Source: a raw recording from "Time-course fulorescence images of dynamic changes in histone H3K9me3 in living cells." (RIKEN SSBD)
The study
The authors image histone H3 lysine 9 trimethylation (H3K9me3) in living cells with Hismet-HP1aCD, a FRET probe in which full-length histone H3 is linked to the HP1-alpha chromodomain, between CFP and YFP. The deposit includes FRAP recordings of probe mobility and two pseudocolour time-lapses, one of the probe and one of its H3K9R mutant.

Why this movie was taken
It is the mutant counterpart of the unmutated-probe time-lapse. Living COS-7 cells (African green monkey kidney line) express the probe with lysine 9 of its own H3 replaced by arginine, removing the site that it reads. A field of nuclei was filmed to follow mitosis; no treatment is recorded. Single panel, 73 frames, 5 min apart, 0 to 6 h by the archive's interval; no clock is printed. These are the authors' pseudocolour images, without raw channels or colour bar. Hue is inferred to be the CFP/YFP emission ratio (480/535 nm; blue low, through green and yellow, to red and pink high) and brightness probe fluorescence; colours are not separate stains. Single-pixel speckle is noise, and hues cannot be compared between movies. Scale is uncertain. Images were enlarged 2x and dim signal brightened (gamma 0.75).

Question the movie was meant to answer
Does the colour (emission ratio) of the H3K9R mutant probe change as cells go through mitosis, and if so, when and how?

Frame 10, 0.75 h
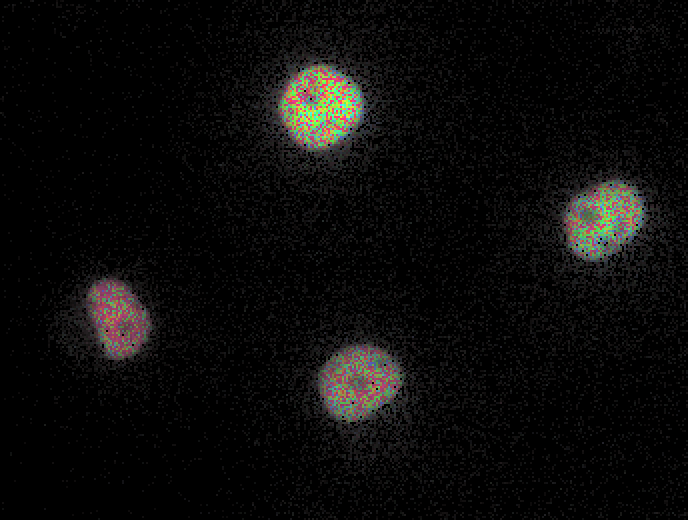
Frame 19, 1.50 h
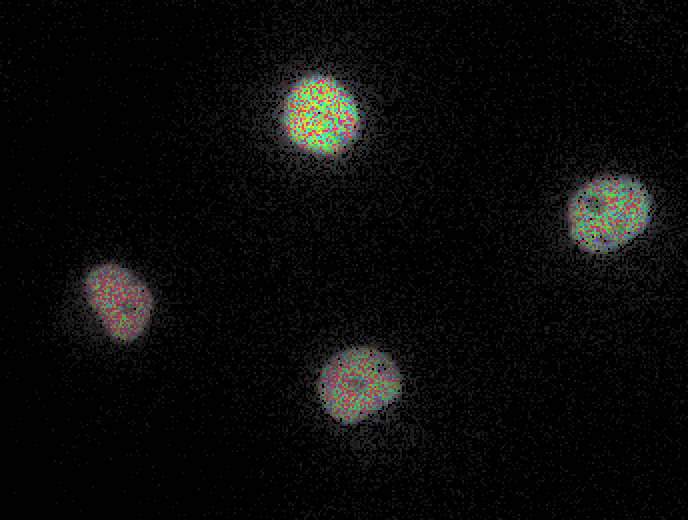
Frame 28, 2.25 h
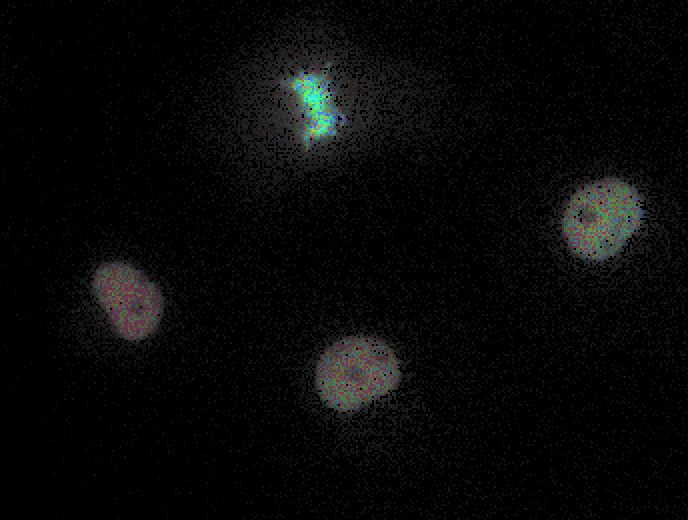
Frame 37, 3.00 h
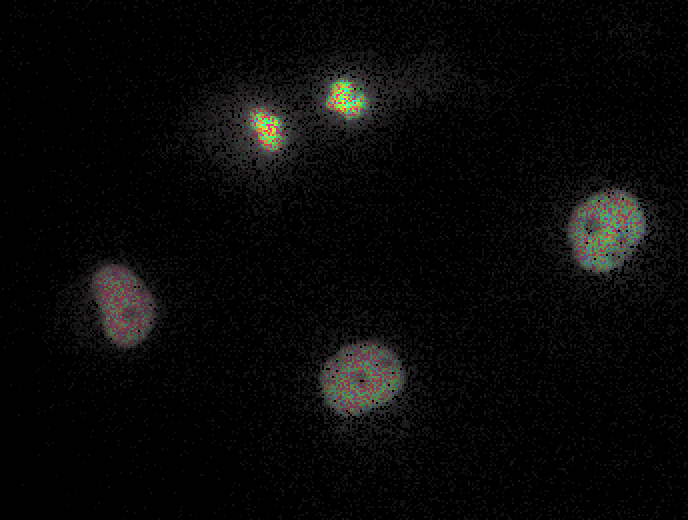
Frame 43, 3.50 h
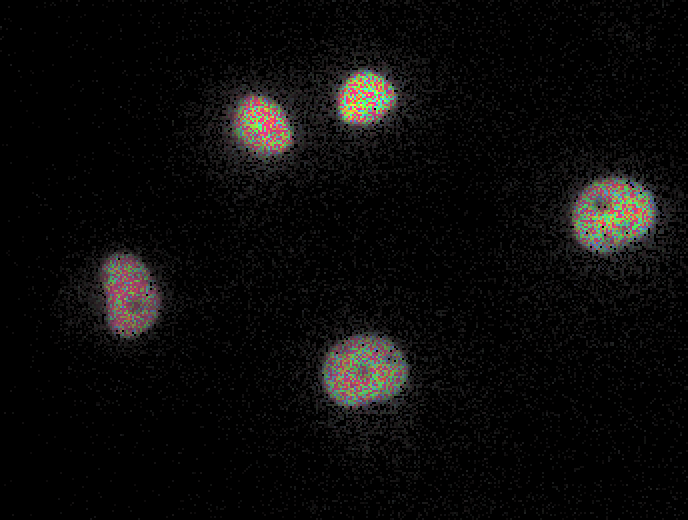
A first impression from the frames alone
The K9-blind mutant still changes ratio in mitosis, toward lower CFP/YFP. Frames: the condensing nucleus loses ratio from about 1.92 h and the metaphase plate stays low, while the interphase neighbours show no matching fall. Knowledge: arginine at position 9 cannot carry the mark, so the probe cannot be reading its own tail. The plate is among the brightest objects in its frames, so a low-signal artefact does not easily explain its low ratio. Inference: the chromodomain may leave endogenous K9me3 when H3S10 is phosphorylated, or packed probes may exchange energy with each other. The earlier notes put the unmutated probe's shift in the opposite direction, so this may be a background response that partly offsets the K9-dependent one. One division and an inferred colour scale limit the claim.

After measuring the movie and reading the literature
K9-blind sensor shifted in one dividing cell
In the one dividing cell filmed, a sensor whose own target site has been destroyed still changed colour as the nuclear envelope broke down; the working sensor also stepped down at that stage in two of two cells, but whether the two steps share a cause, and whether either is optical, is untested.

What cannot be tested comes first. There is one mutant division, with no raw channels and no non-FRET control, so neither the cause nor the generality of the change can be settled.

The mutant probe cannot read its own tail and should stay flat in mitosis. In 1 of 1 division it does not. The median ratio index falls from 0.615 +/- 0.026 to 0.380 +/- 0.017 and returns to about 0.65 in the daughters; 3 of 3 interphase neighbours stay within 0.025 of their starting values while the display dims them. The fall survives at matched brightness (0.62-0.66 against 0.34-0.36) and appears deep in the nucleus. Clipped pixels become fewer. The observation is confirmed.

Its timing needs correcting. Prophase is nearly flat (0.618, then 0.591). The fall starts at frame 24, with a halo around the still-round nucleus, and chromatin's share of probe light then drops from 0.83 to 0.69 by frame 25. This looks like envelope breakdown rather than condensation, and it argues against chromodomain release by H3S10 phosphorylation, which starts earlier.

The unmutated probe leaps before breakdown (0.28 to 0.79; 0.44 to about 0.9) and steps down at breakdown (0.78 to 0.59; 0.92 to about 0.73) in 2 of 2 divisions filmed through it. The reader's idea of a background response that offsets the K9-dependent one is therefore compatible with both movies. It is not demonstrated: the unmutated step could be real unbinding, its prophase values are 33-44% clipped, and one matched brightness bin in cell 3 shows no fall. At anaphase the movies diverge, with the mutant rising and the unmutated probe falling in 3 of 3 divisions.

My leading cause is loss of soluble, higher-ratio probe, at only about 35%. Chromatin light falls and returns with the ratio (r = 0.73), and unmutated cells 1 and 2 have pink mitotic cytoplasm. Against it, mutant cytoplasm is hardly redder than an ordinary halo, unmutated cell 3 steps down without visible haze, and mutant recovery begins before light returns. An optical effect of rounding is almost as likely (about 30%): total mutant light drops about 20%, and cell 3 dips sharply in brightness at breakdown. Packing FRET is about 20%.

The nearest paper I opened, a review (PMC8491620), describes this class of sensor but, in the passages read, no such mutant shift. Peng 2018 could not be opened, and the source was not found; its Fig. S4C probably shows this division. This is a caution about reading such probes in mitosis. It needs raw CFP and YFP, focus control and more mutant divisions.

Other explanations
1. Optical or background effect: rounding, defocus with different CFP and YFP focus, unequal background, channel lag (about 30%).
For: no raw channels; total light falls about 20% in the mutant at NEBD; in unmutated cell 3 chromatin light dips sharply at f157 (5.10 to 2.03 in control units) and partly returns, as a focus change would do.
Against: fall at matched brightness and at all depths; neighbours flat. None of these excludes chromatic focus in the rounding cell itself.

2. FRET between neighbouring probes in packed chromosomes (about 20%).
For: right sign; whole plate affected.
Against: little change in prophase; the ratio rises on the sister plates while chromosomes remain compact (compaction timing is established knowledge); bright core 0.34-0.36 to 0.45-0.49. In favour again: the unmutated probe falls at anaphase in 3 of 3 divisions.

3. Chromodomain leaving endogenous K9me3 after H3S10 phosphorylation (about 10%).
For: only trans binding remains to the mutant.
Against: phosphorylation starts before NEBD (established knowledge), where the mutant moves by only 1 SD; if high ratio means bound, the unmutated probe should fall in prophase, but it rises.

4. pH or ionic change acting on YFP (about 3%): not testable.

5. Display autoscaling or clipping alone (about 2%): rejected by flat neighbours and the falling clipped fraction.

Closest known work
Nearest opened: PMC8491620 (passages only; review). Same: chromatin-bound FRET sensors, including an HP1-chromodomain H3K9me3 sensor (Peng 2018) used with an H3S10ph sensor. Differs: the passages read give no mitotic shift of a site-dead mutant. Left as possibly new: the timing of such a shift at NEBD, in one cell.
PMC6294946 (Peng 2018, named by that review; tried, not available): probably the closest experiment; whether its mutant shifts in mitosis is unchecked.
PMC2752582 (Sasaki 2009, H4 acetylation FRET; tried, not available): same sensor family.
PMC3694102 (passages): FLIM-FRET between tagged H2Bs shows further compaction of metaphase chromosomes on ATP depletion. Differs: no H3 or chromodomain probe, no NEBD time course.
PMC9224986 (passages): H3K9me3 staining barely detectable in early mitosis of mouse ES cells. Differs: endogenous mark, antibody staining.
PMC6629662 (opened): acetylation FRET probe; no match for mitosis.

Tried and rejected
Rejected: autoscaling (neighbours dim but keep their hue); clipping; low-signal bias on chromatin; edge misregistration as sole cause; repeated frames.
Went against my reading: the mutant cytoplasm test; unmutated cell 3 stepping down without haze; opposite anaphase directions; in unmutated cell 3 the dimmest matched bin shows no fall (0.77 in prophase, 0.78 at metaphase) although brighter bins do (0.98-1.0 to 0.71-0.72); 33-44% of unmutated prophase pixels are clipped, so those step sizes are unreliable.
Could the processing have made it? The input is a per-pixel ratio in clipped pseudocolour, perhaps without background subtraction. Gamma was undone and 2x enlargement in the mutant movie removed; all frames were used. These steps do not make the fall, but averaging ratios from a possibly defocused cell could contribute.
Discarded: a check (wrong start coordinates). A check stopped on a code error after printing the figures cited; missing controls were run in a check.

